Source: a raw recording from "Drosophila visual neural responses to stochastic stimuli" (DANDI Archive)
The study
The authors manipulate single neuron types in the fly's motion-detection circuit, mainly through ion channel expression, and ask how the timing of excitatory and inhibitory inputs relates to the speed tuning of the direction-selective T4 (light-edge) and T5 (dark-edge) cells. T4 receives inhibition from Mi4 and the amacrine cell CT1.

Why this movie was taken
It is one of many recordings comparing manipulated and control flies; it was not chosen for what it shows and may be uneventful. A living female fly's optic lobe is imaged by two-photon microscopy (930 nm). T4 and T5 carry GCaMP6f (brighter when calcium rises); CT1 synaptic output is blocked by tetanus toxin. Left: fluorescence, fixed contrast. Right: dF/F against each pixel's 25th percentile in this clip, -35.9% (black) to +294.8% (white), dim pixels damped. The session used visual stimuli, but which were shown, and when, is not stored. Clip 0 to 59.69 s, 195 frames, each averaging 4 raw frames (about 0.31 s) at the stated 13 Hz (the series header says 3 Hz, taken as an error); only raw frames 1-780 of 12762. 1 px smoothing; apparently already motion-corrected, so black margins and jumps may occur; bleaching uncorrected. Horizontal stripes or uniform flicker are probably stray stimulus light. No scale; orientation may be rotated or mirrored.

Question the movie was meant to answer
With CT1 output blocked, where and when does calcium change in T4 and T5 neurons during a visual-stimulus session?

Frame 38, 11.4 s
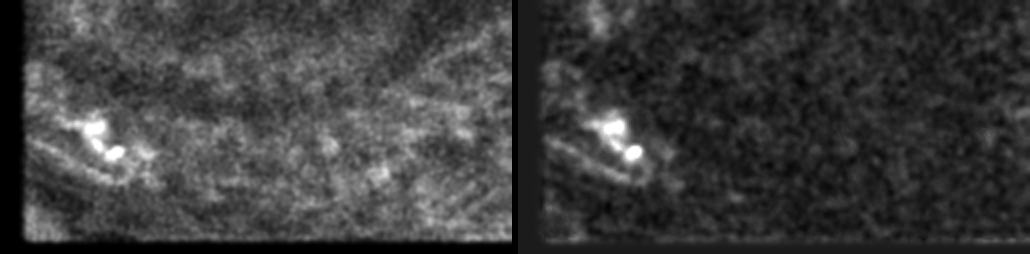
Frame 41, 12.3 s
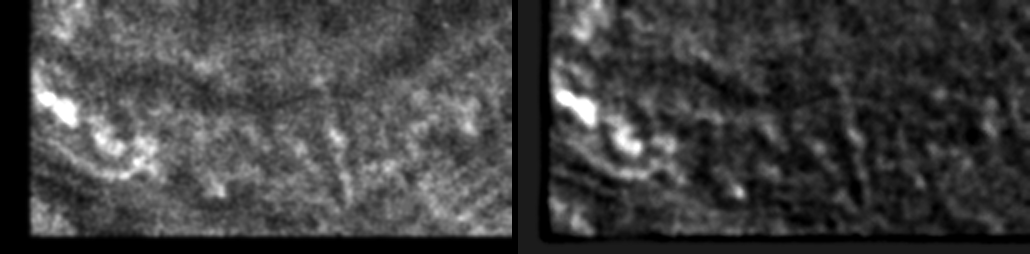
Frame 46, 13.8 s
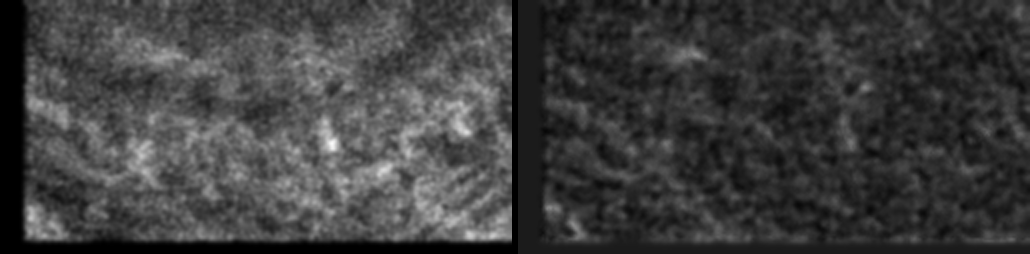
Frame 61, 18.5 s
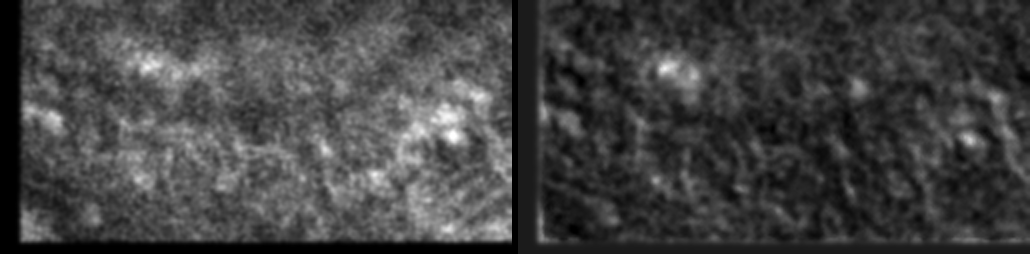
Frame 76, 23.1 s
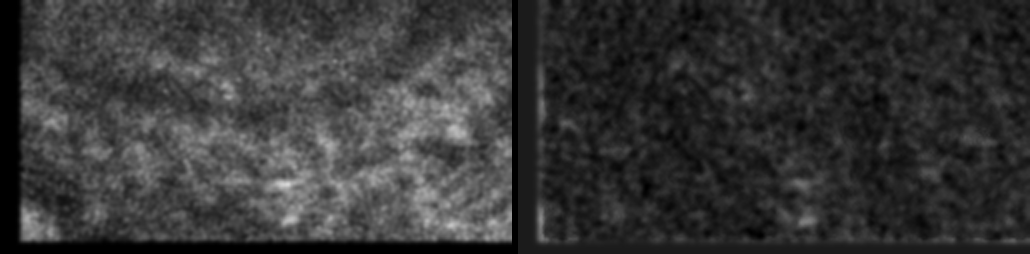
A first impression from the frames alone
The same row of arbors is crossed in opposite orders, with very different response size. At 11.4-12.3 s an inner cluster lights first and groups nearer the edge follow. At 24.0-24.6 s the edge groups light first and activity moves inward. The full-strength signal at 11.4-12.3 s reaches the top of the dF/F scale, while the inward pass over nearly the same sites is much weaker. If moving edges drove both passes, this is a possible within-fly comparison of opposite directions at the same sites with CT1 blocked (inference). Different contrast, speed, edge polarity, adaptation or cell sets could also explain it, and the first pass is not a clean sweep because the innermost group stays active until about 12.9 s.

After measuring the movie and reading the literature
Two passes start differently, but cause is untested
In one fly, a row of motion-detecting nerve branches lit up twice, strongly from its middle and then weakly from its edge, but partly different branches seem to have been active and the visual stimulus is unknown, so the two cannot be compared as opposite movements.

The tests that would decide this cannot be run: there is no stimulus log, no 13 Hz data, and only 780 of 12762 raw frames. What follows rests on two passes in one fly.

The first reader saw a row of T4/T5 arbors lit strongly from inside to edge at 11.4-12.3 s, then weakly from edge to inside at 24.0-24.6 s, and suggested a comparison of opposite edge directions with CT1 output blocked. After re-registration, needed because the frames still move by up to 14 px, all six row sites respond in both passes, and all six respond less in the second.

The order does change. By half-rise time the two middle sites lead both edge sites by 1.3-1.5 frames in the first pass. In the second, all four inner sites trail the edge, but only the two innermost clearly so; the middle sites' intervals against the outermost site include zero. The first pass is not a one-way sweep: about 70 px of the middle row rises together. The innermost groups rise early or with the edge but have their main peak after it. I had read this as one order shared by both passes; that holds for peaks only, so I have dropped it.

The same cells are probably not being compared. A neurite loop below the row reaches 1.7 dF/F in the first pass and 0.04-0.10 in the second, when the row's own gain predicts at least 0.35. The amplitude ratio runs from 4.2 at the edge to 1.3 innermost, and the early first-pass pattern resembles the second poorly (r about 0.2). Against this, the late first-pass pattern is closer (up to 0.49), neighbours blend, and a focal-plane change could hide the loop, since both passes fall in displaced frames. Movement alone is unlikely: similar displacement elsewhere does not brighten these sites comparably.

Other movies do not support a special effect. My first null mainly measured co-activation. Against random order, pairs active in both orders are unremarkable in this movie (52, range 44-63), and exceed chance in two of five others, one of them not a CT1-block fly. Order and at least two-fold size differences go together less often than chance here (15, range 18-31). The control had only eight usable pairs.

Seen: two responses with different starting sites and sizes. Inferred: partly different cells. Untested: visual drive, direction, polarity, subtype and any role of CT1. That different T4/T5 subtypes in each column prefer different directions is established (PMC7069908), so no new principle is left. The source paper could not be opened.

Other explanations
(1) Opposite edge directions over largely the same cells, direction setting amplitude (about 18%). For: half-rise reversal at I1/I2 and overlapping sites. Against: middle row rises together, later innermost peak follows the edge, loop missing in pass 2, and in this clip order and size differ together less often than random order gives (15 vs 18-31).
(2) Same cells and direction with other contrast, speed or adaptation (about 8%). For: innermost main peaks follow the edge in both passes. Against: half-rise order reverses; uneven gain.
(3) Movement or focal-plane change as main cause (about 9%). For: both passes fall in displaced frames; it could remove the loop in pass 2. Against: I1/I2 already reach 1.9 in f38 at 2 px shift; other frames displaced at least 5 px give I1 at most 0.38 and E2 at most 0.23.
(4) Spontaneous or state-linked activity (about 5%): not excluded, no stimulus log.

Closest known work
Nearest opened: PMC7069908 (review, passages): four T4/T5 subtypes per column, each preferring one of four directions, with preferred-direction enhancement and null-direction suppression and CT1 input on the null side. Same: neighbouring arbors expected to answer different directions through different cells. Differs: known stimuli, no CT1 block in the passages read.
PMC13211874 (passages): T4/T5 imaging with C2/C3 blocked; null-direction responses rise. Differs: other cells blocked, known directions.
PMC8371135 (passages): CT1 as leading-side OFF inhibition in a T5 model. Differs: no such comparison in the passages read.
PMC5582866 and PMC4978522: not opened (abstracts); preferred-direction enhancement and null-direction suppression.
Left as new: only this two-event description in one fly; no new principle.

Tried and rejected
Could not be run: matching to stimulus direction, polarity and speed; 13 Hz order; the other 11982 raw frames; stable-plane check.
Rejected or withdrawn: undoing shifts from margins (content moves with them); a single slope for pass 1 (+0.25 whole row, -0.24 outer part); my first statement that both passes share one edge-to-innermost order (true for main peaks, not half-rise); the first pair count (no null) and the timing-shuffle null (detects co-activation), replaced by; 'upper layer moves inward in both passes', because U2 peaks first in pass 1 (f39) and U4 early in pass 2 (f81), a check.
Could processing make it? Four-frame averaging (0.31 s bins) makes lags below one frame unsafe, including I3's lead and I1/I2's pass-2 lag. Saturation (751 pixels at f39) makes pass-1 amplitudes lower bounds and can move peaks. One plane and 9 px regions mix neighbours. The 6% excerpt limits this to two passes. None easily makes the 1.3-1.5 frame middle lead in pass 1.

